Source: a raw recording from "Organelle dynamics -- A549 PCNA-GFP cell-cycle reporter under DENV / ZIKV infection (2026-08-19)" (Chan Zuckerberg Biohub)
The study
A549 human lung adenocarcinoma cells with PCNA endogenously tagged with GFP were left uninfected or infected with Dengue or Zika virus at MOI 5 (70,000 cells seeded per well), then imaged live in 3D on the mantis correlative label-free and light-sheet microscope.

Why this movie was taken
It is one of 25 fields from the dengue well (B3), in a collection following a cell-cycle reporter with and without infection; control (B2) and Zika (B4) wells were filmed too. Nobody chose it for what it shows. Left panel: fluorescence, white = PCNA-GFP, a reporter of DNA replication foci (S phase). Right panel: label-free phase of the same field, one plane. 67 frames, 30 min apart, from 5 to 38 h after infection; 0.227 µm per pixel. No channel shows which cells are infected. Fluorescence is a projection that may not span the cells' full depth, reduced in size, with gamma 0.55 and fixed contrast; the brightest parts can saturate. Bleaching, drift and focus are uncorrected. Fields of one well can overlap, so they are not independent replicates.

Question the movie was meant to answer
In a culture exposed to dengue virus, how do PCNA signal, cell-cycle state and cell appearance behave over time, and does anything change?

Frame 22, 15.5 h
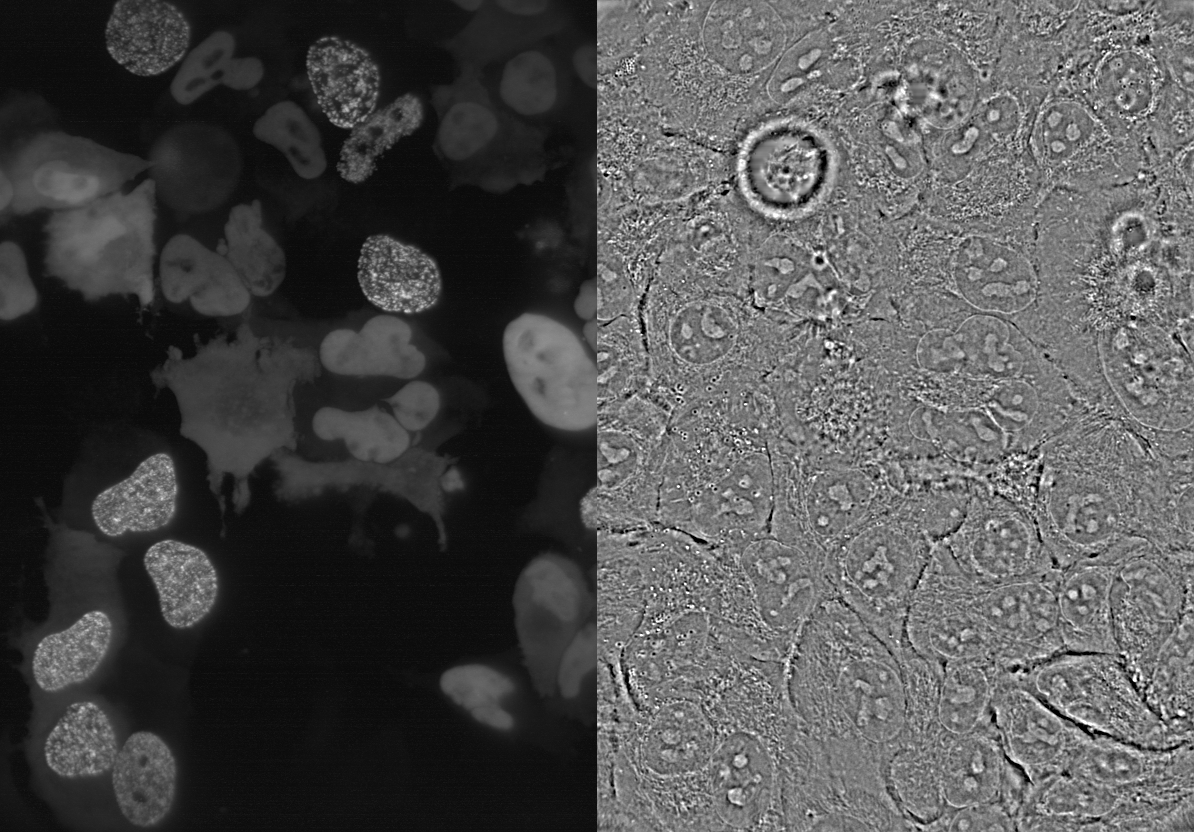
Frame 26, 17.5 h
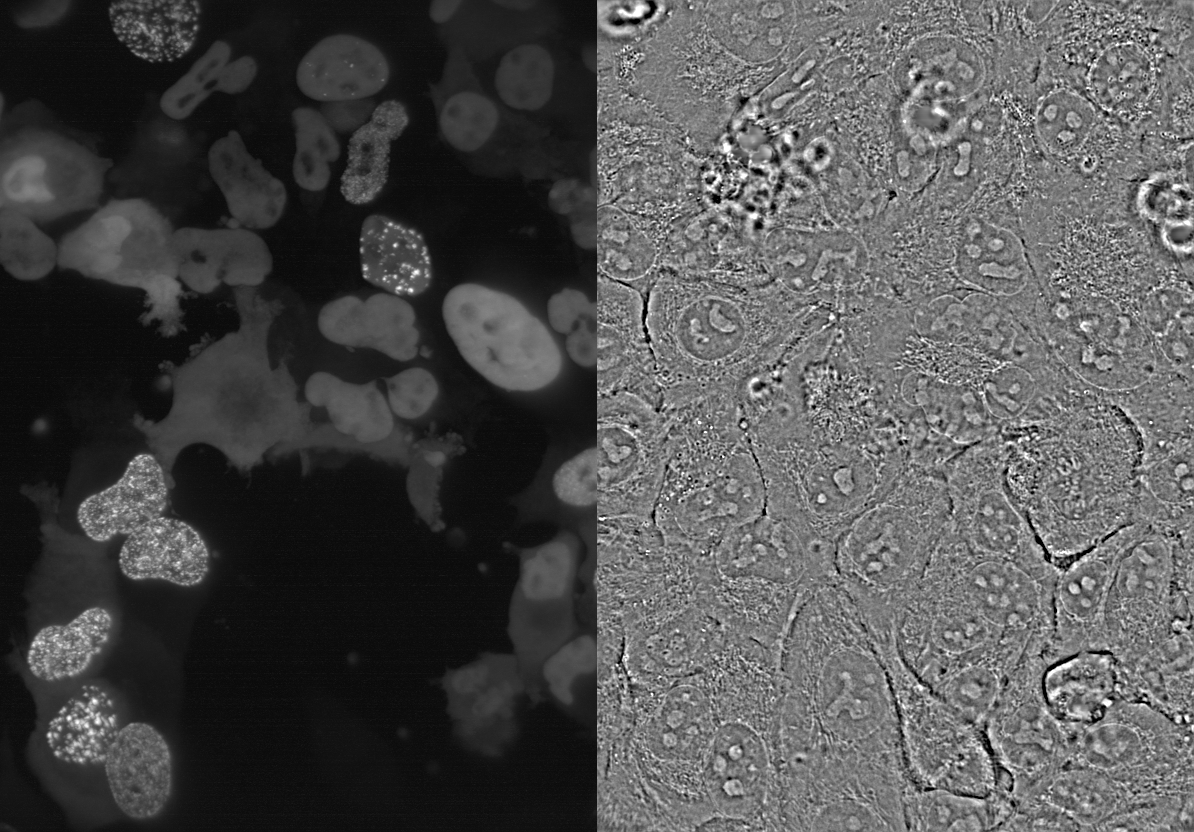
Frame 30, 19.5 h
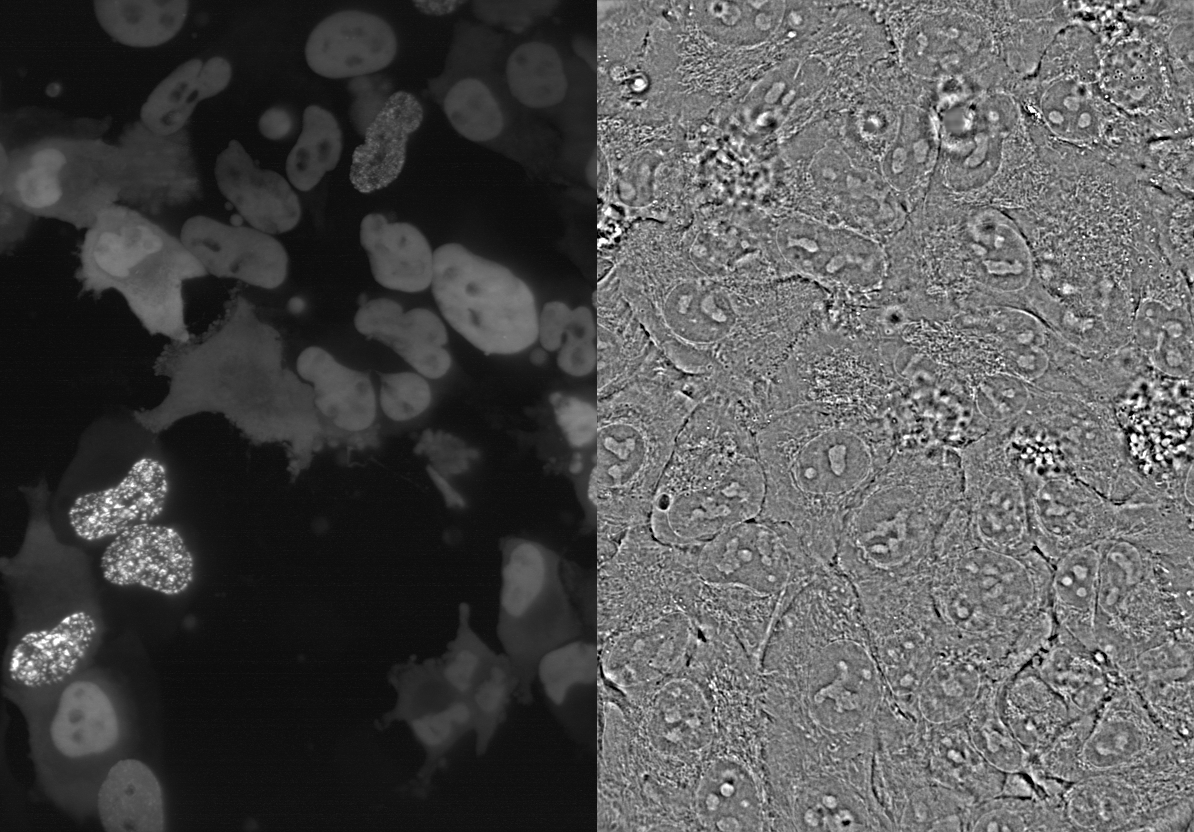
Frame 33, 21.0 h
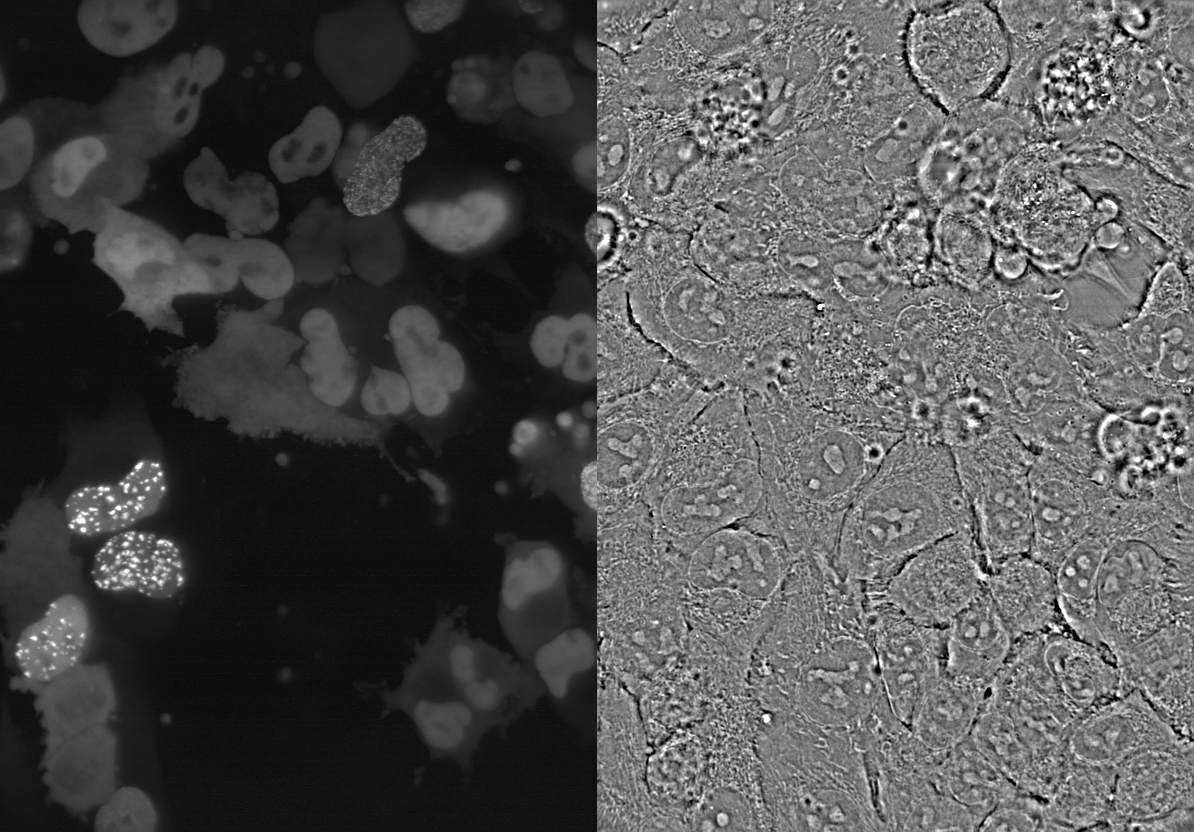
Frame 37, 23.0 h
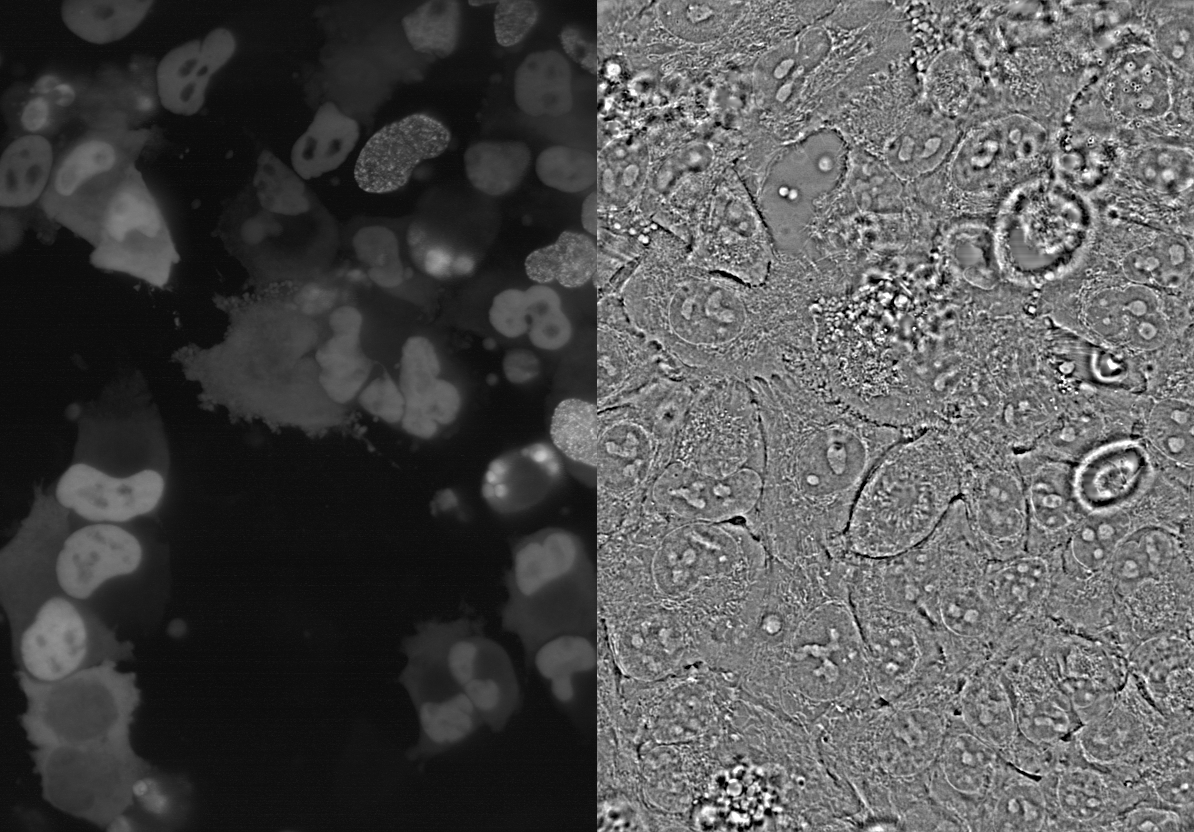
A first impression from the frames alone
S phase of at least 20 h with fine foci, no late-stage clumps, ending in death. Frames: this nucleus gains PCNA foci by about 14.5 h, enlarges into a dumbbell, and still has fine foci at 35.0 h. It never shows the large clumps that precede S exit in the central and lower-left nuclei. It then contracts and beads from 35.5 h. Known: PCNA normally passes from fine foci to larger, late-replicating clusters. Inference: fork progress or origin firing was slowed, or the mid-to-late transition failed, so the cell died without finishing replication. Lower-left nuclei in this field took about 12–14 h, and my notes give about 14 and 15.5 h for two uninfected nuclei. Dengue could act through nucleotide depletion, checkpoint stress or interferon, but infection of this cell is not shown.

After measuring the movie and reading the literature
One long, unfinished DNA-copying phase before death
One cell in a dengue-exposed culture kept its DNA-copying spots for at least 20 hours without the usual final stage and then died, but one of nine timed uninfected cells copied for as long, so a role for the virus is not shown.

The tests that could tie this nucleus to dengue cannot be run here: nothing marks infection or DNA synthesis, there is one well per condition, and control fields are sparser. The one refutation test available went partly against the claim.

The observation is sound. In one nucleus PCNA foci appear between 14.0 and 14.5 h and are still there at 35.0 h, at least 20.5 h later. The nucleus then collapses and beads within three frames. Every frame was viewed, so this is one nucleus. It never forms the large late-replication clumps, which the same measurement detects in other nuclei.

Duration is not specific. Eight uninfected nuclei took about 14-16.5 h and ended in clumps, but a ninth, misshapen, kept foci for at least 21.5 h without clumps and survived the film. Two dengue-well nuclei finished S in about 16 h, like controls. The combination with death was seen in 1 nucleus and in 0 of 5 other movies.

The foci also fluctuate. Contrast drops from 0.21 at 25.0 h to 0.073 at 27.0 h, recovers to 0.18 at 31.5 h, then fades to 0.06 by 35 h. The first dip is no more than controls can show: the slow uninfected nucleus dips to 0.068 and recovers. Only the last fade, just before death, stands apart, and it may equally mark a dying cell or an S exit whose clumps were missed.

Other nuclei show clearer, sustained dispersal within S: 3 of 8 hand-picked dengue-well nuclei and 1 of 1 hand-picked Zika nucleus, against 0 of 18 control tracks. Two regain their foci and one fragments. The target fails this criterion. These nuclei were chosen by eye, fields of a well may overlap, and three control hits of an automatic detector were not inspected. The projection may not span the whole nucleus, and mean intensity drops in one dispersing nucleus, so a depth effect could contribute. Asynchrony between neighbours argues against field-wide defocus. No projection effect is likely to create 20 h of foci.

PCNA leaving foci and returning is known for hydroxyurea-stalled forks (PMC11765805). Applying that here is inference. In Zika-infected neural progenitors, checkpoint kinases were not activated (PMC9093132), so a checkpoint cause should not be assumed. The record has no paper, and searches found no account of prolonged S or PCNA dispersal under dengue.

I conclude that this is a real single-cell observation of slow, probably unfinished S phase. A viral cause is possible (about 0.25) but not shown. A blind, density-matched count over all 75 fields with antigen and EdU staining would decide.

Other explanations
1. Ordinary long S of a lobed or abnormal A549 nucleus followed by unrelated death (about 0.35). For: the misshapen uninfected nucleus with at least 21.5 h, no clumps and a similar contrast dip. Against: that cell lived to the end of filming and shows no terminal fade.

2. General stress of a dying, crowded or phototoxic culture, with or without virus (about 0.4; overlaps the best explanation). For: debris, and vacuolated cytoplasm beside the nucleus at f58-61. Against: control fields filmed alike lack sustained dispersal (0 of 18), but they are sparser, so this is not decisive.

3. Projection or focus effect on contrast (about 0.15 for the dispersal events; under 0.05 for the 20.5 h duration). For: the projection may omit part of the depth, edge sharpness was not measured, and mean intensity falls in the right nucleus at dispersal (0.166 to 0.129). Against: events are not synchronous between neighbours, and in other2 a clumped nucleus is sharp beside a dispersing one.

4. S was finished about f57-61 and a brief clump stage missed (about 0.1). For: diffuse signal and a nucleolar hole return at f60-61. Against: control clump stages last several frames, and puncta remain at f61.

5. Identity swap (under 0.03): excluded by frame-by-frame viewing.

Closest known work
PMC11765805 (opened, passages by keyword), the nearest: live PCNA/RPA1 imaging in HeLa, PC3 and DU145; hydroxyurea removes PCNA from foci within minutes and restart restores it. Same: reversible loss of PCNA foci in S. Differs: drug, no virus, minutes rather than hours. Left as new: only that similar-looking dispersal appears without the drug in a few nuclei of virus-exposed wells; mechanism untested.

PMC9093132 (opened, passages by keyword): Zika in human neural progenitors causes DNA damage and mitotic catastrophe with no ATM/ATR/Chk1/Chk2 checkpoint activation. This argues against assuming a checkpoint mechanism here. Differs: Zika, other cells, mitotic failure; no PCNA time course in the passages read.

Abstract only, not opened: PMC3447815 (live PCNA stages of S); PMC4191428 (drug replication stress, S-phase accumulation and PCNA foci); PMC9606669 (Zika, DNA breaks, DNA-PKcs).

No paper on prolonged S or PCNA dispersal under dengue was found, in an openly licensed title/abstract search only.

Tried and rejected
- 'The target's mid-S dip separates it from controls': withdrawn. Its f45 values sit at the control edge and the slow control matches them. Its 3 interior frames with p10/mean above 0.78 are isolated.
- 'Mean intensity rises during dispersal': withdrawn; it falls in the right-hand nucleus.
- Watershed tracking lost the target; early disc dips at f46-48 were off-nucleus and corrected in a check.
- Texture tracks chain nuclei, e.g. 31 h in other8; viewing exposed the real slow control.
- Automatic detector: main 7, other2 8, Zika 5, controls 4/2/1 hits. Many are S exit, mitosis or track swaps, so raw counts are unused. The four other6 hits looked like these; the three in other7 and other8 were not drawn, so a control dispersal among them is not excluded, though long tracks there were seen in strips.
- Two further detector hits in other2 (f30, f42) and two in Zika (f49, f66) may be dispersal or S exit; not counted.
- Dengue and Zika nuclei were picked by eye, so 3 of 8 and 1 of 1 are not frequencies.
- The folder other4 was already present, was not opened by me and was left unused.

